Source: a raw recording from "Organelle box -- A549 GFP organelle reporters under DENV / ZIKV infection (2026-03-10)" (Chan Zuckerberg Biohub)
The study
Live A549 human lung adenocarcinoma cells, each well carrying one GFP-tagged organelle marker, were imaged in 3D on a spinning-disk confocal in two uninfected wells, one dengue-virus well and one Zika-virus well. With this marker there are 16 dengue, 16 Zika and 29 uninfected fields. The collection allows organelle markers and label-free cell structure to be compared across these conditions over time.

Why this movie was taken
It is one field of the dengue well, C5. Left: GFP-tagged G3BP1, a marker for stress granules, as a maximum projection that may not span the whole cell depth (gamma 0.7, fixed contrast; the brightest parts can saturate). Right: one plane of label-free phase, reconstructed from brightfield. Scale 0.353 µm per pixel. There are only 4 frames, at 0, 6, 12 and 18 h after the first; filming began a few hours after virus was added, exact delay and dose not given. No channel shows which cells are infected. Cells can move, divide or detach unseen between frames; bleaching, drift and focus are uncorrected. Fields of one well may overlap and are not independent replicates. The field was not chosen for what it shows.

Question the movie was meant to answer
Do the distribution and brightness of G3BP1-GFP, and the cells' shape, number and phase appearance, change over 18 h in the dengue well, and if so, in which cells and when?

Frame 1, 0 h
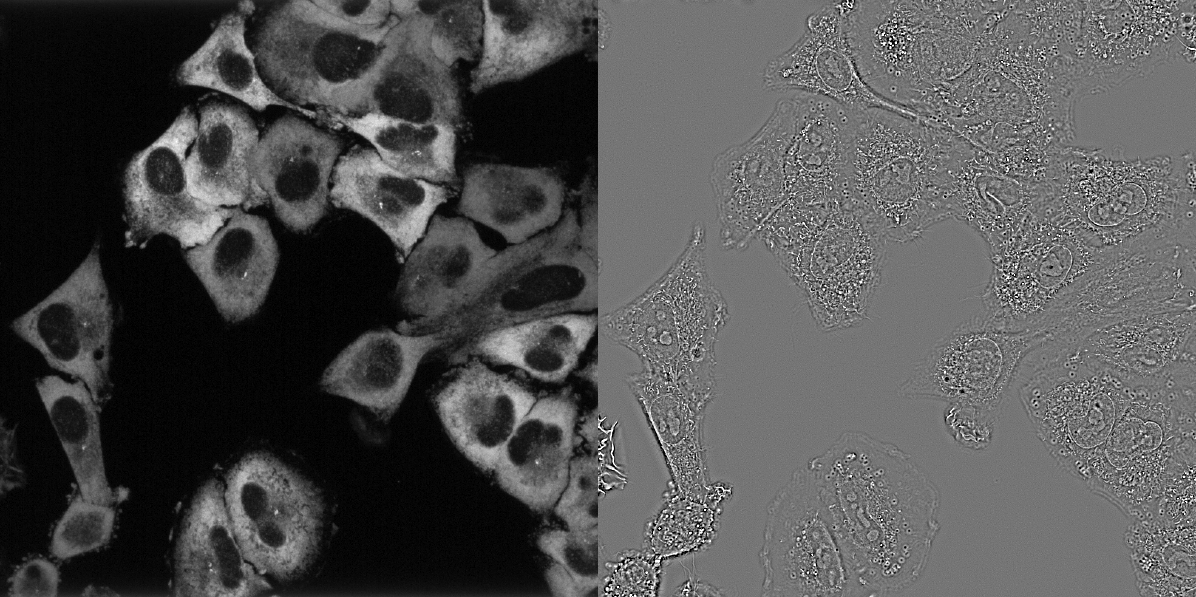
These A549 lung cells are largely unstressed by the G3BP1 readout: G3BP1-GFP is spread through the cytoplasm and largely excluded from the nuclei, as expected of an RNA-binding protein dispersed among translating mRNAs. In other work, when kinases such as PKR phosphorylate eIF2α, translation initiation stalls, ribosomes run off, and G3BP1 condenses with the exposed mRNA into many cytoplasmic stress granules. Dengue replicates its RNA on remodelled ER membranes and makes double-stranded RNA that can trigger PKR, yet flaviviruses often blunt granule assembly (PMC5225315), and dengue RNA can bind G3BP1 (PMC4081823). The movie therefore asks whether G3BP1 condenses, stays dispersed or changes in amount as infection proceeds.

Several cells carry one or a few small bright specks, mostly beside the nucleus. Uninfected cells of this line carry the same specks, so they are probably a baseline feature, such as tagged protein in a perinuclear compartment or autofluorescent lysosomes, and not an early response to virus. G3BP1 level differs several-fold between neighbours, probably from uneven reporter expression, so brightness alone cannot identify infected cells. Most cells are flat and spread in loose islands with clear nuclei and granular cytoplasm. One cell near the bottom looks binucleate by G3BP1 exclusion, but in phase the outline appears to run on between the two parts with a nucleolus in it, so it is more likely one long nucleus with cytoplasm lying across its waist. A small, rounded, G3BP1-poor body beside one cell may be a dying cell or fragment, but nothing ties it to virus.

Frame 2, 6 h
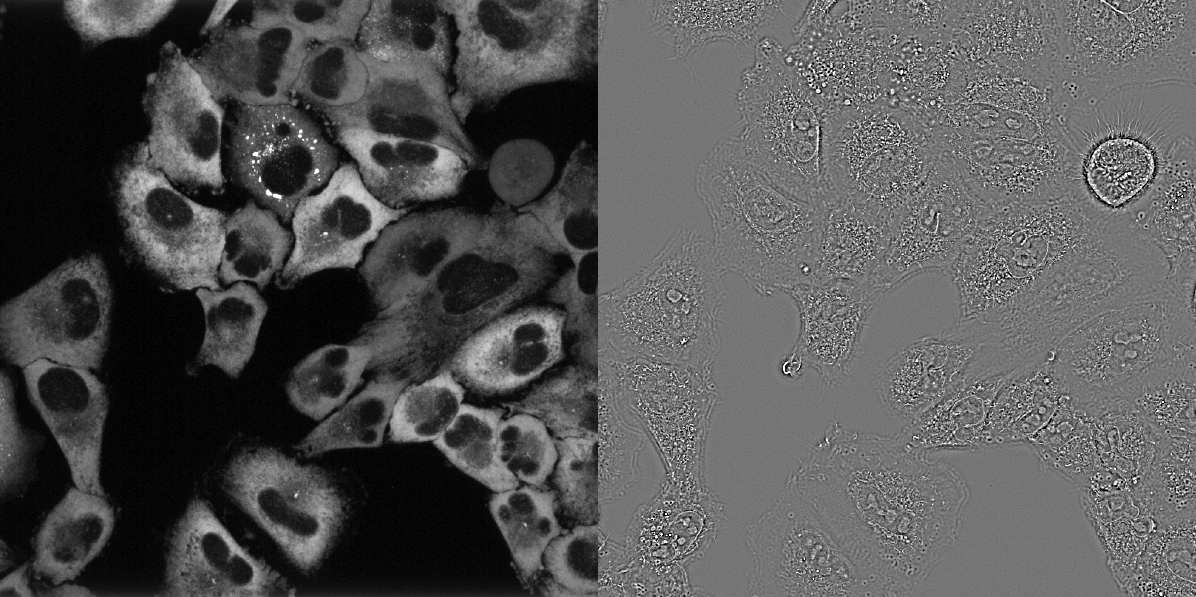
One cell in the upper island has switched from dispersed to condensed G3BP1. It is probably the cell that already had a small G3BP1-free body beside its nucleus. About thirty or more bright granules of mixed size, some fused into larger clumps, now surround the nucleus, and the remaining cytoplasm has dimmed by about a quarter, against less than a tenth across the field, suggesting recruitment from the dispersed pool. This fits a stress-granule response to stalled translation. Dengue double-stranded RNA acting through PKR is one possible trigger, although in liver cells dengue activated PKR without raising eIF2α phosphorylation or forming granules (PMC5225315); another stress could do the same, and infection is unmarked.

The response may not be confined to that cell. A dimmer cell at the top of the same island now carries many fine, faint specks scattered through its cytoplasm, which could be small condensates forming. The few perinuclear specks in most other cells have not expanded.

Elsewhere the cells look viable and are probably dividing. One rounded cell, anchored by radial retraction fibres, has G3BP1 throughout, as expected in mitosis once the nuclear envelope opens. Small, closely packed cells with lobed nuclei at lower right may be recent daughters.

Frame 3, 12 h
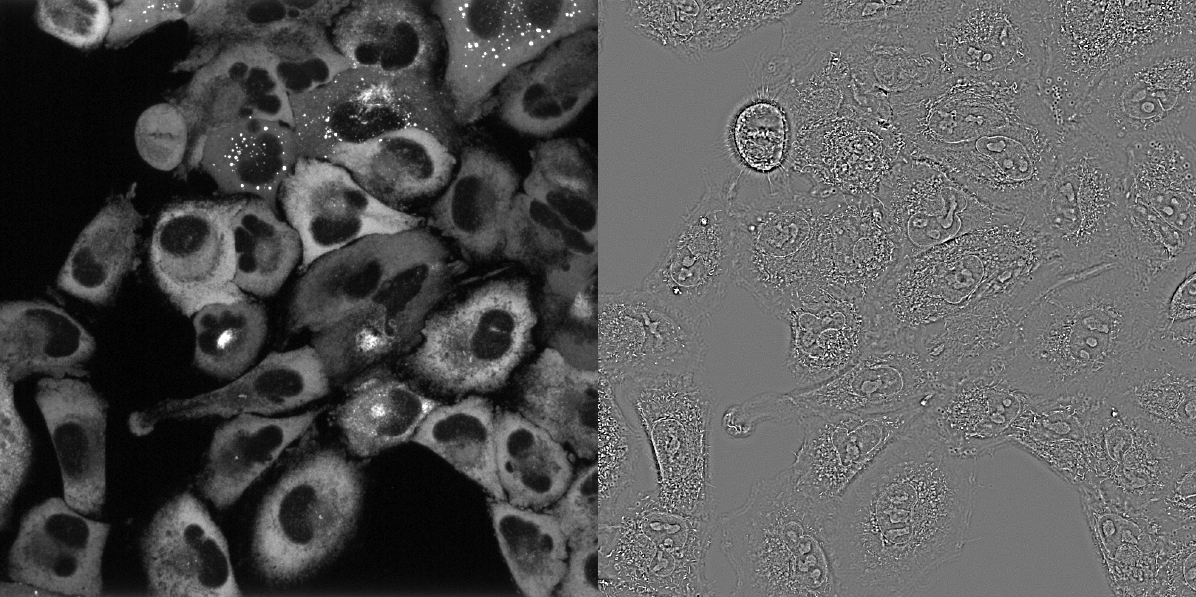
Condensed G3BP1 is now found in several cells rather than one or two, and it takes two forms. In the upper island, a cell that is probably the granular one from 6 h still carries scattered round granules, though the large clumps are gone and less of its G3BP1 is condensed. A large cell with two nuclear profiles at the top right now has a similar array in evenly dimmed cytoplasm, and a cell cut by the top-left edge has another. These fit stress granules, either persisting or re-forming.

At least four other cells concentrate G3BP1 in a compact, partly granular patch against the nucleus. One, with a lobed nucleus, probably had only a faint haze there at 6 h. An upper-island cell combines a perinuclear cluster with scattered specks. These patches could be G3BP1 gathered at dengue's perinuclear ER replication sites: in Zika-infected cells G3BP1 colocalises with double-stranded RNA (PMC6613768), and in dengue-infected cells with viral RNA, including puncta of its subgenomic RNA (PMC4081823). Collected aggregates or lysosomal material could look alike.

Most cells keep G3BP1 dispersed, which fits asynchronous or uneven infection but does not prove it. A rounded cell with a metaphase plate shows that division continues, and the condensate-bearing cells remain attached.

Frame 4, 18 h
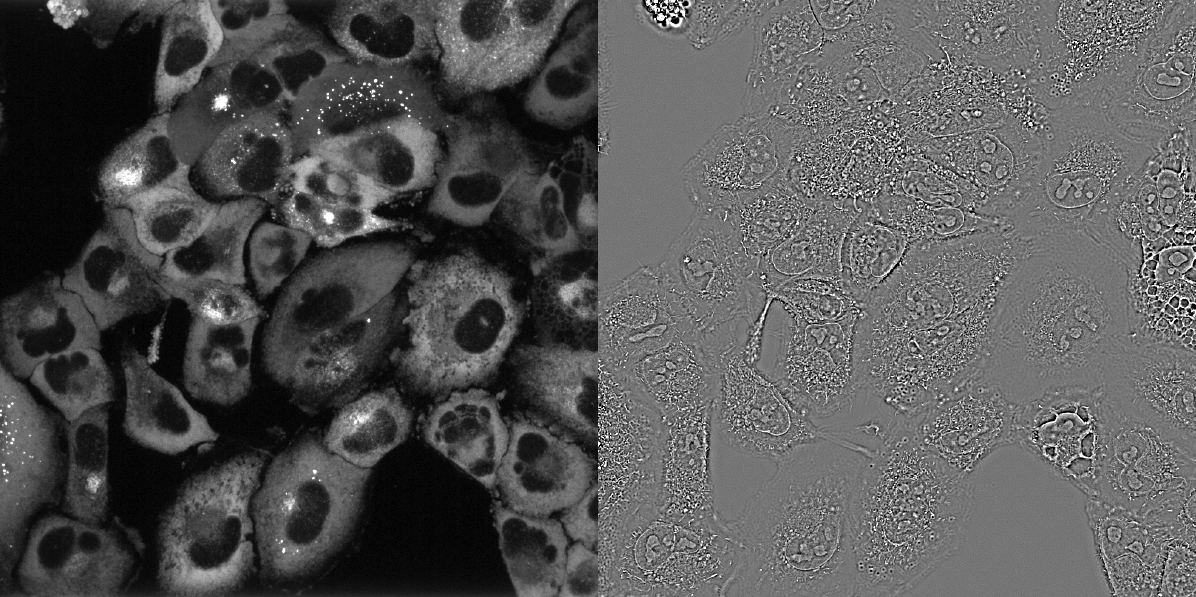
Perinuclear G3BP1 gathering has become the commoner pattern, now in roughly ten cells across the field. The patches are also changing: in the lobed-nucleus cell, the compact patch is looser and dimmer, and in a lower-centre cell it has spread into fine specks. One newly affected cell in the upper-middle island has a bright patch together with dense small granules. Such remodelling fits a dynamic assembly better than a fixed aggregate, but cannot tell viral replication sites from Golgi-region or lysosomal material.

Scattered granules do not simply accumulate; some are dissolving. The first granular cell has traded its large granules for fewer, finer specks and its cytoplasm has brightened while the field has not. The top-right cell, if the same one, has likewise gone from bright granules to fine specks in brighter cytoplasm. G3BP1 therefore seems to be returning to the dispersed pool, as stress granules allow. Meanwhile a left-edge cell has a new array, and the upper-island cell with a mixed pattern now has mostly discrete granules. Granules form and dissolve cell by cell, not in step.

Some cells are now visibly damaged. One cell at lower right and one or two overlapping cells at the right edge are filled with large G3BP1-free vacuoles, sharply outlined in phase, probably swollen ER or endosomal compartments; a bright G3BP1 patch lies among those at the right edge. A rounded, blebbing cell at the top left is probably dying. Dengue injury is plausible but not shown, since infection is unmarked.

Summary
G3BP1 normally disperses among translating mRNAs. When translation initiation stalls, it condenses with released mRNA into stress granules that can dissolve again. At 0 h these A549 cells keep G3BP1 cytoplasmic and mostly dispersed, with only a few small specks, which uninfected cells share. By 6 h one upper-island cell holds about thirty or more granules in dimmed cytoplasm, a pattern typical of stress granules, and a second shows faint, fine specks. By 12 h G3BP1 is condensed in several cells in two forms: scattered granules, and compact patches against the nucleus. By 18 h roughly ten cells carry perinuclear patches, some loose or speckled, while granule-bearing cells remain few. Two early granular cells have by then lost their large granules and their cytoplasm has brightened, so the granules come and go. In other work, dengue-infected liver cells showed only few, sporadically oscillating granules, or none (PMC5225315), which this resembles.

The population still grows: mitotic cells appear at 6 and 12 h, and cell cover rises from about 40% to 53% of the field, though spreading and migration may contribute. Two or three vacuolated cells and one probably dying cell appear by 18 h. Dengue double-stranded RNA activating PKR could explain the granules, and G3BP1 binding to viral RNA could explain the patches; neither mechanism is shown here.

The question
Partly. G3BP1 distribution changes: one cell has a clear granule array at 6 h, several cells show granules or patches at 12 h, and patches are commoner at 18 h. Most cells still keep G3BP1 largely dispersed. Three uninfected fields from two wells, over the same 18 h, show no granule arrays, bright patches or vacuole-filled cells; a second dengue field and a Zika field develop all three. The changes are therefore associated with the virus wells, though with so few wells and fields this is not proof, and they are not specific to dengue. Brightness shows no virus-linked trend: median cell signal falls about 15% here, and 6 to 16% in the uninfected fields, so bleaching or cell spreading may explain it. Cell cover also rises in uninfected fields, so growth has clearly not stopped here. Most cells stay attached with ordinary phase texture. Without an infection marker, the movie cannot say whether the changed cells are the infected ones. Six-hour gaps leave timing and some identities uncertain.

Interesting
1. Perinuclear patches and scattered granules may be different assemblies. Patches could be viral replication sites, collected aggregates or lysosomal material; in Zika-infected cells G3BP1 colocalises with double-stranded RNA (PMC6613768). I am confident there are two patterns, but unsure what they are. Staining for double-stranded RNA, NS3, eIF3, poly(A) RNA, Golgi and LAMP1 would help; cycloheximide should dissolve true stress granules.

2. Several patches sit in nuclear indentations. Expanding perinuclear membranes might deform the nucleus, but lobed nuclei are common in cells without patches at 0 and 6 h and in uninfected fields, so the patch more likely fills an existing hollow. Frequent imaging with ER and nuclear-envelope markers could show which comes first.

3. Two or three cells form large G3BP1-free vacuoles by 18 h. Paraptosis-like vacuolization, described for Zika (PMC7508361), or swollen endosomes are possible. Similar cells appear in the other dengue field and the Zika field but not in the three uninfected fields, so a link to infection is plausible; their origin is not known. ER and endosomal markers with viral staining would test this.

